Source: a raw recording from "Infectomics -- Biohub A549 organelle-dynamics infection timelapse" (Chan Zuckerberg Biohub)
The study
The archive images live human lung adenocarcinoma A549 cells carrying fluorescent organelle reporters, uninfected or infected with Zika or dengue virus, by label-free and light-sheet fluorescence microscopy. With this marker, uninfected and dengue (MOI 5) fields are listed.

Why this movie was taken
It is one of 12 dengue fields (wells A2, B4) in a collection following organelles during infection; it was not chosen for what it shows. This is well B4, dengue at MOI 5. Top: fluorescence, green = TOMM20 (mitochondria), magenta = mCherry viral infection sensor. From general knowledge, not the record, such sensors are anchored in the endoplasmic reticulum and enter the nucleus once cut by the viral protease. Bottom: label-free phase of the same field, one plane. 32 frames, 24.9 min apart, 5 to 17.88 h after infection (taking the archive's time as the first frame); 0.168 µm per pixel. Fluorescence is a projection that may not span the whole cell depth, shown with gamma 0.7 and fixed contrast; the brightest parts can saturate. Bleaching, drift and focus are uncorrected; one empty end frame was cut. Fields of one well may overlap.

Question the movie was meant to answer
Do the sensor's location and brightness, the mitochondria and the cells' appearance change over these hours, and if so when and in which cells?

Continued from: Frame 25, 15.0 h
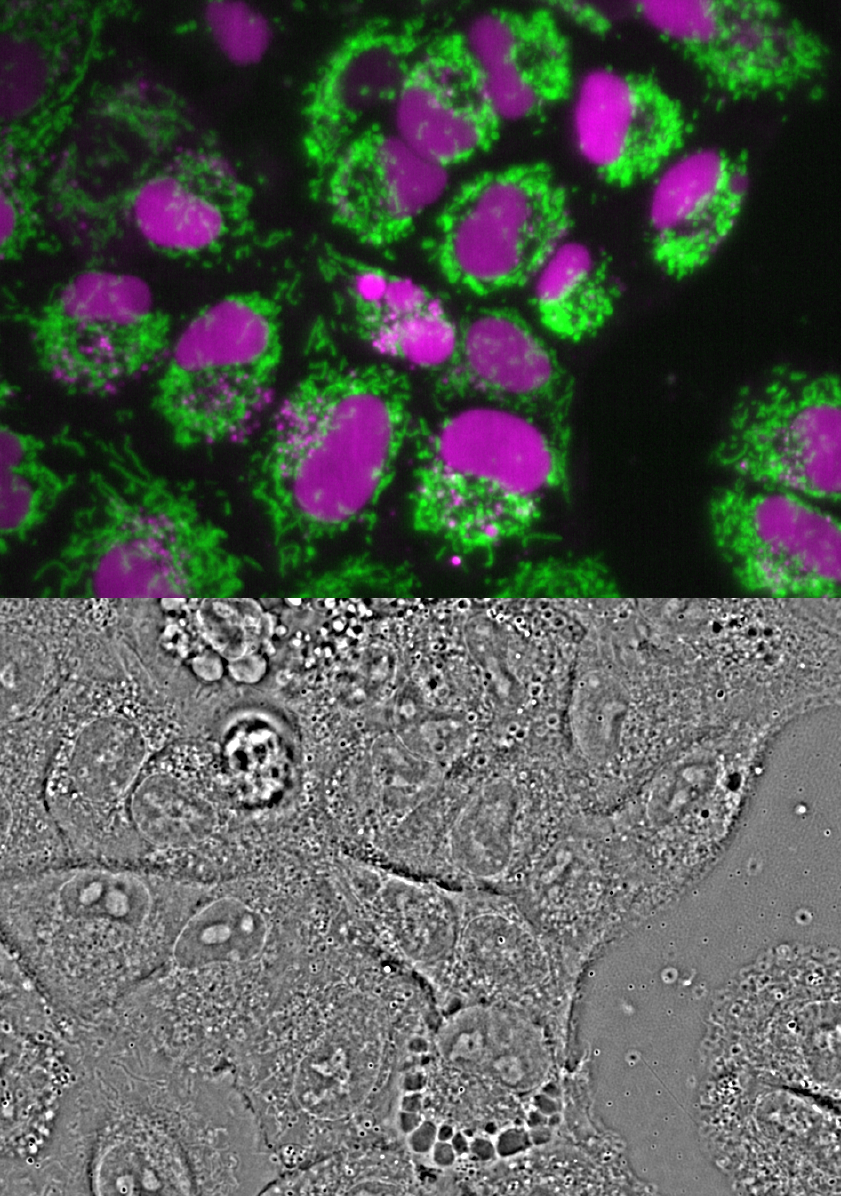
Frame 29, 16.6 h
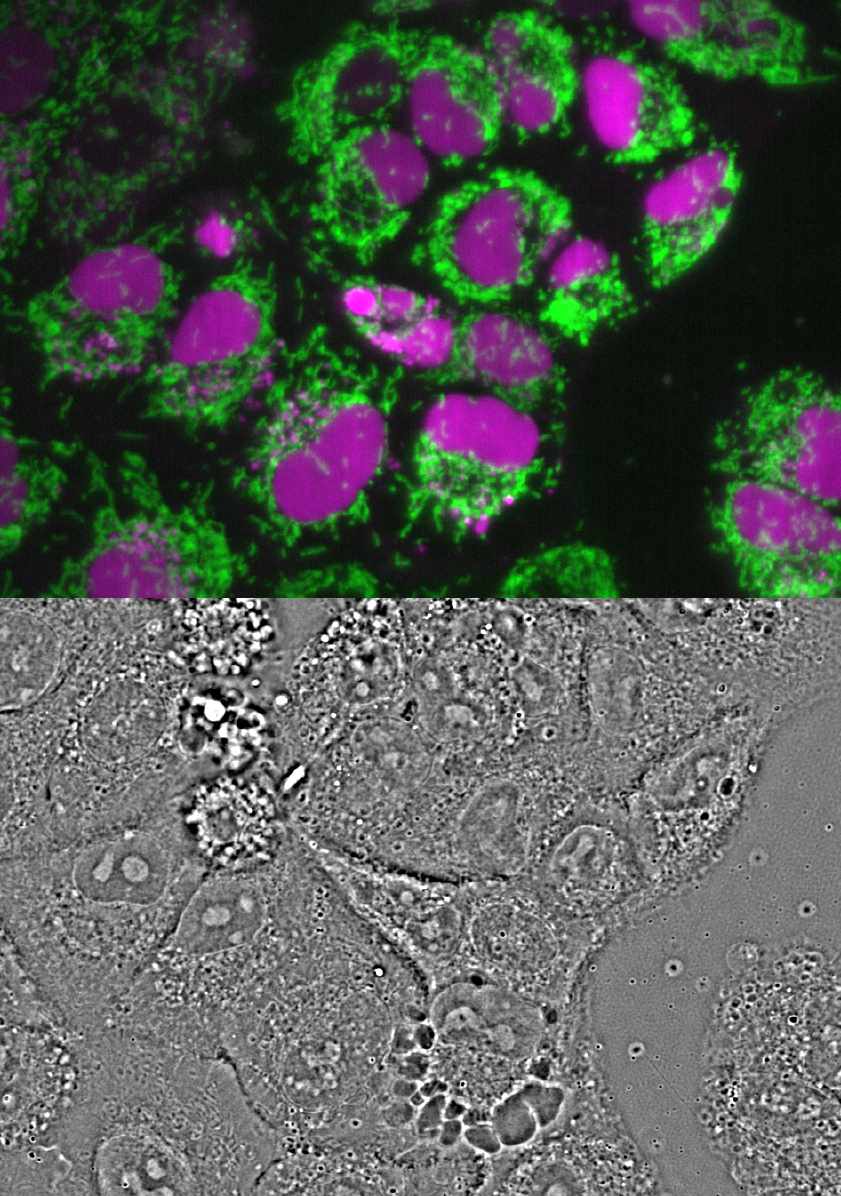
A fourth cell dies, and its nuclear sensor was already strong while it was flat and intact at 15.0 h. By 15.4 h its nucleus is crescent-shaped and its cytoplasm has contracted; by 15.8 h it is a blebbed ball holding a small mCherry remnant and a few mitochondria. Rapid contraction with nuclear shrinkage favours apoptosis. It lies near the earlier dead cells, so local infection or signals from dying neighbours are possible, but chance and non-viral stress remain open.

The third dead cell's compact mCherry fades abruptly by 15.4 h, probably leaking as membranes fail, although movement out of focus could contribute.

The vacuolated cell survives: its belt coarsens into fewer, larger compartments, consistent with continuing fusion and swelling, while its nucleus becomes notched but retains mCherry. Bright puncta near the vacuoles are compatible with endolysosomal involvement. Its mitochondria have not collapsed, and other survivors retain threads and rods without a shared nuclear sensor rise.

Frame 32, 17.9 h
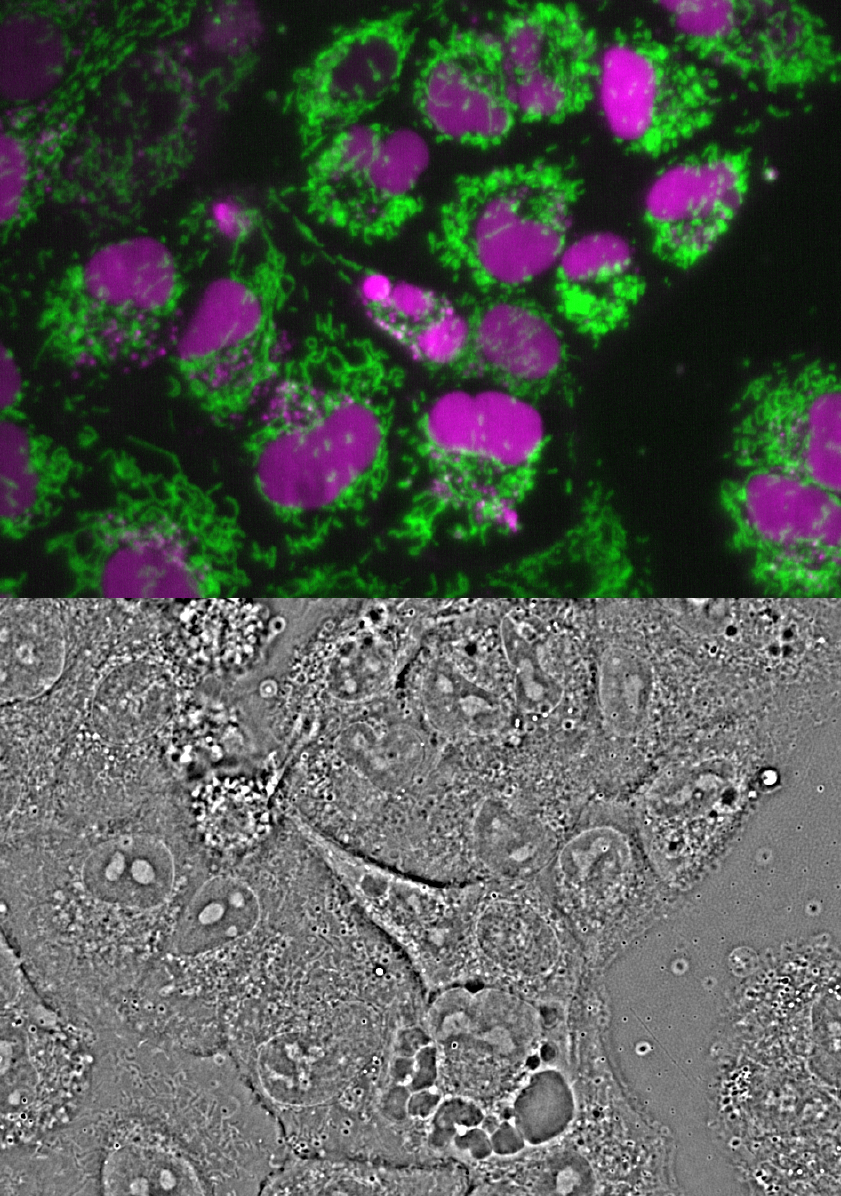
No new cell collapse appears before the movie ends. The vacuolated cell keeps remodelling: large compartments at its lower right are pressed together with a partial partition at 17.0 h, still look separate at 17.5 h, and are replaced by one rounded compartment by 17.9 h, favouring late fusion with osmotic swelling. Its notched nucleus retains mCherry, and its mitochondria spread as threads and rods toward the vacuoles, so the cell is distorted but not visibly dying.

The small central cell stays anchored by a tapering process reaching the dead-cell cluster, with mitochondria aligned along it, probably on microtubules. Its nuclear mCherry is split among several lobes or bodies. Nuclei in a few neighbours also indent, one around mCherry puncta, probably pressed by crowded organelles. The dead cells flatten or blur, and the last one's mCherry remnant shrinks, suggesting continued breakdown.

Survivors again show no shared nuclear sensor rise or mitochondrial fragmentation. Their sensor stays concentrated in nuclei over a depleted cytoplasm, while uninfected cells still hold theirs around the nucleus at this time. Most sensor-bearing cells here are therefore probably infected, even though they remain attached and keep their mitochondrial networks.

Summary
In these A549 cells, the sensor should be held at the ER until viral protease frees mCherry to enter the nucleus, while TOMM20 outlines the mitochondria. Sensor was already nuclear in many cells at 5 h. The cytoplasmic mCherry haze then fell by about half by 7.9 h, while tracked non-dividing nuclei were typically about 30% brighter by 8.7 h and about 55% brighter by 12.1 h. In uninfected fields, sensor stayed around the nucleus and its haze did not decline.

The sheet kept cycling: two neighbours divided by 5.8 and 7.1 h, a third cell apparently did by 7.9 h, and both free-edge cells split by 9.6 and 10.8 h. Sensor left compact nuclei at mitosis and returned in daughters.

Four cells at the upper left and upper margin then collapsed into blebs, seen at 11.2, 12.9, 15.0 and 15.8 h, probably by apoptosis. All had nuclear sensor beforehand: weak in the first, moderate in the second, strong in the last two. From 13.7 h, one of the large pair built vacuoles that coarsened until 17.9 h. Survivors stayed attached and kept mitochondrial threads and rods.

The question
Sensor location and brightness change early and broadly. Redistribution is under way by 5.0 h; cytoplasmic loss is strongest by about 8 h, nuclei brighten modestly until about 12 h, and no sustained shared rise follows. Loss of haze with nuclear gain points to cleavage, whereas accumulation, focus or bleaching alone would not produce both. Most sensor-bearing cells are therefore probably infected. Two limits remain: the uninfected fields come from one separate well, and this is earlier than the roughly 8 h onset of a similar reporter in another cell line (PMC9640912), so the true onset is not captured and the infection clock may be offset. Cell appearance also changes: cells divide from 5.4 to 10.8 h, die from 11.2 h, and one vacuolates from 13.7 h. Mitochondria show no lasting fragmentation; shortening at 7.9 and 13.3 h reversed and coincided with lower TOMM20 signal.

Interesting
1. The vacuolating cell kept its mitochondria and nuclear sensor while its compartments apparently fused and swelled. This could be macropinosome or endosome swelling, or ER dilation, from infection or other stress. The coarsening is certain; the origin is not. Dextran uptake, ER and LAMP1 markers, and viral NS3 staining would separate these.

2. Similar bleb-forming deaths occur in two other fields of this dengue well, but none was seen in three uninfected fields, so infection probably contributes. Sensor level alone does not predict death, because many cells with bright nuclei survive. The clustering of these four could be local spread, signals from dying neighbours or chance. Caspase and viral-antigen labels with spatial statistics across wells would test it.

3. The small central cell, brightest for mCherry, carried a round body beside a lobed nucleus, ending with several mCherry-rich lobes or bodies. A micronucleus from an earlier faulty division is plausible, with moderate confidence, though a thin bridge could be missed. DNA and lamin labels in three dimensions would decide, and cGAS staining would show whether it triggers innate sensing.

